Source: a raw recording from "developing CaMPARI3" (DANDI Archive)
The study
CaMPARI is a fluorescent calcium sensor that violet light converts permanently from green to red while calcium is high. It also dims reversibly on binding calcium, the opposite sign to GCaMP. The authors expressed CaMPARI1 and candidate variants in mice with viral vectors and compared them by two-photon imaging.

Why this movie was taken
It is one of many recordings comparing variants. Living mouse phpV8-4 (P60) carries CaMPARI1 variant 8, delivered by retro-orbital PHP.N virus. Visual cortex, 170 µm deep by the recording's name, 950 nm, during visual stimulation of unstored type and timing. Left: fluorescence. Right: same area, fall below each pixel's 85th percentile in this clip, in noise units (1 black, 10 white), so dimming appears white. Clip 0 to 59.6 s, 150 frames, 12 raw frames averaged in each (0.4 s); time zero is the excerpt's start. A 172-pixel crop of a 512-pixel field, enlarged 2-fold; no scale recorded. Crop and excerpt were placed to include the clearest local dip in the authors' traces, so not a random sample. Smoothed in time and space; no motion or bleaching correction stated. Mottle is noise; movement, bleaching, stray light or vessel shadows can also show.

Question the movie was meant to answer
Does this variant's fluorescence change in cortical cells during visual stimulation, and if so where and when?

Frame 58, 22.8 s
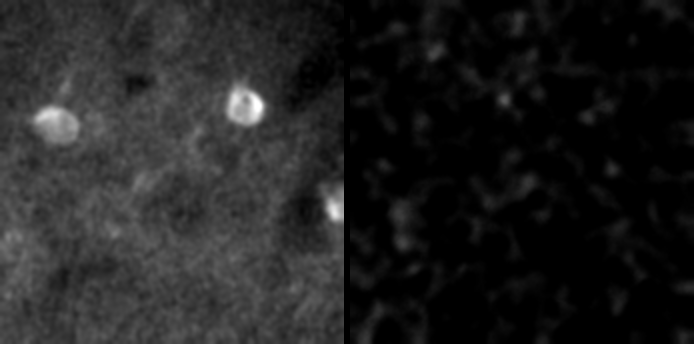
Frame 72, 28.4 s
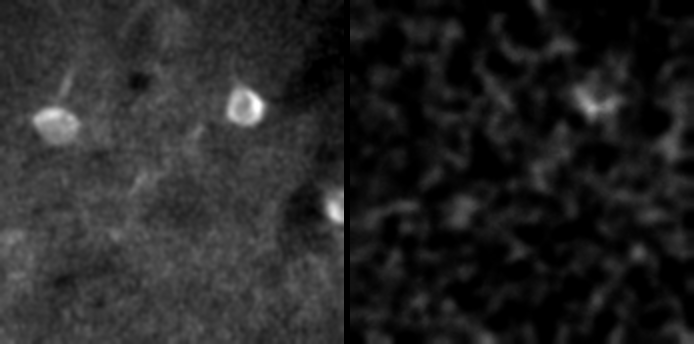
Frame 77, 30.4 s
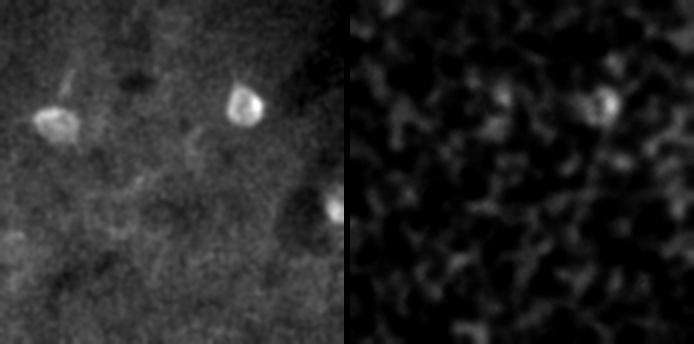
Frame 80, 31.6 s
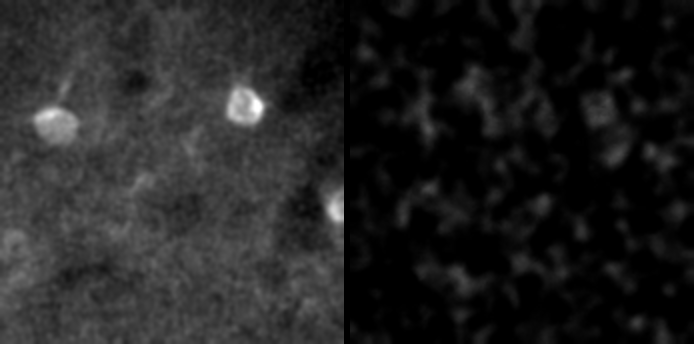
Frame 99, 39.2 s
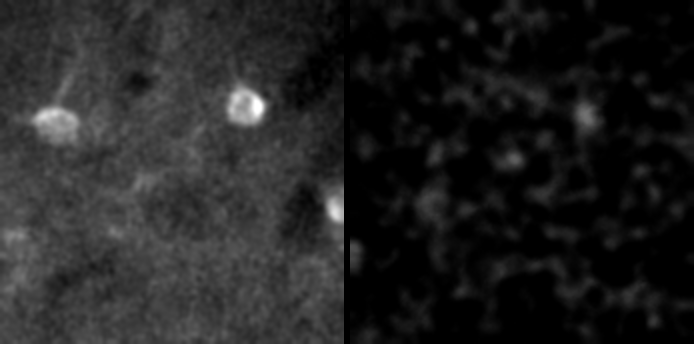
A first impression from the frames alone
One neuron dims reversibly through its cytoplasm for about four seconds, without a matching change in its neighbours. Seen: dimming joins up over this soma from 27.6 s, fills the cytoplasm by 29.2 s as a ring around a weaker centre (about 6% at 29.6 s in the earlier notes), and is close to flicker by 31.6 s. The other complete soma barely changes. Established: CaMPARI dims reversibly on binding calcium. Inference: a spike burst followed by calcium clearance. Rim geometry, reversal and single-cell selectivity argue against bleaching or general light loss. Movement is weakened because a similar pointed outline at 49.6 s brought no ring. The faint cell that comes into focus during the second episode is not evident here. The clip was chosen for its dip, so one event says nothing about rate or visual tuning.

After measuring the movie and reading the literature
A neuron dims briefly, probably from calcium
One visual-cortex neuron loses about 5% of its displayed fluorescence for about three seconds and recovers, most likely an ordinary calcium response, though a second cell at the image edge also dims and neither the cause nor a link to the visual stimulus could be tested directly.

What could not be tested comes first: the recording has no calcium-insensitive colour, depth measurement or stimulus log, so the cause of this dimming is inferred.

What is seen is solid. A neuron in mouse visual cortex dims and recovers within about four seconds. The soma falls 5.1% and its unsaturated cytoplasm 6.0% at 29.6 s, half-recovered by 31.6 s. None of 231 neuropil patches of the same shape fell as far. After removing motion, field brightness and background texture, with the model learned outside the event, the cytoplasm still falls about 5%, deeper than all 82 comparison windows. Averaging and smoothing over 0.4 s could not create it, but choosing an excerpt around a dip biases its depth upward and says nothing about rate.

Two parts of the first description fail. The ring is only one stage: the nucleus dims first, as a streak, although the order lies within about two standard deviations of normal wander. And the cell is not alone: of three bright somata, two dip. The one cut by the image edge falls 2 to 3% in both episodes; the other complete soma does not.

This sensor darkens when it binds calcium, so a burst of activity is the likeliest cause, at about 75%. Vessel shading is a serious contributor: the nearby dark vessel grows slightly, neuropil loss increases toward that side, and both dipping cells lie there. It can account for the edge cell. It struggles with the main cell, which loses about 8.6% after offset correction while adjacent neuropil loses 3.4%. GFP controls elsewhere show such shading during gratings. A local depth shift remains possible.

Whether the stimulus drove the cell is open. The 9640 frames divide into 40 blocks of 241, matching a published protocol of eight directions, five repeats, and four seconds of grating plus four of gray. Field signals in two of six movies follow that period. On this clock the cell dims in two of seven trials, by 6.0 and 6.2%. But the phase match ranks only 0.05 to 0.10 among possible shifts, and the soma without a clear dip ranks no worse (0.05 to 0.07). A cell in the same mouse does not follow the clock. I put a visually evoked response at about 50%.

Reversible somatic dips appear in three of five other movies, strongest in variant 15. The nearest paper opened, PMC9871923, already reports V1 neurons dimming during gratings with CaMPARI1 and CaMPARI2. What is left as new is one cell in one sensor variant: ordinary, and useful mainly as a sensor check.

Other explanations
Vessel (hemodynamic) shading as main cause: about 10%; as a contributor, likely. For: dark vessel area 6103 to 6329 px (sd 120); neuropil loss grows toward the vessel side (-2.7 counts on a base of 186 in the rightmost band); both dipping somata lie on that side; GFP in V1 dims with gratings. For the edge cell, loss is about that of its surrounding band, so shading may suffice there. Against for the main cell: multiplicative shading should match its neuropil, and does not (8.6 vs 3.4%, using the largest plausible offset).
Axial movement: about 10%. For: streak-like start through the nucleus; an earlier 12-component regression cut the residual to -1.0%. That basis included the event frames and overfit the other soma (+2.3%). The leave-event-out version leaves -4.9%. Against: unchanged width and texture. A tilt or local z shift with no texture signature is not excluded.
Noise: about 3%. Bleaching: about 1%, since it recovers.
Spontaneous calcium: about 25 of the 75 points given to calcium.

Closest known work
PMC9871923 (opened), nearest: CaMPARI1 and CaMPARI2 in mouse V1, 950 nm, 30 Hz, gratings of 4 s then 4 or 8 s gray; some neurons dim during gratings, some only for certain orientations; the Figure 4A caption says example traces are shown. Same: reversible somatic dimming in V1 under visual stimulation. Differs: parent sensors, injected virus. Left as new: only that variant 8, delivered systemically, shows a dip in this cell.
PMC6202339 (opened): CaMPARI2 grating responses in V1; Figure 4b caption describes example traces.
PMC10570384 (opened): CaMPARI2, mainly photoconversion.
PMC12119086 (opened): GFP dims with gratings through vessel occlusion; basis of a rival.
PMC7318612 (not opened, abstract listing only): z-motion artefacts.

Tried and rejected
Background PCA with event frames included: overfit, replaced by leave-event-out regression. Nucleus-before-cytoplasm as a finding: within about 2 sd of wander. Strict single-cell selectivity: rejected, 2 of 3 bright somata dip. Folding at 241 frames: clear in 2 of 6 field signals; in this movie the field carries only 2% of variance at 241, rec_15979898 peaks near 214-223 and rec_15979999 near 260. Automatic onset phases (70 events, R 0.32) mix noise and repeated cells, so their p is not used. Processing as cause: 12-frame averaging and 0.4 s smoothing cannot make a 3 s local dip but do blur onset order; the fixed contrast clips 88 px; excerpting around a dip biases the depth upward and forbids a rate. A check stopped on a function argument and was rerun as a check.

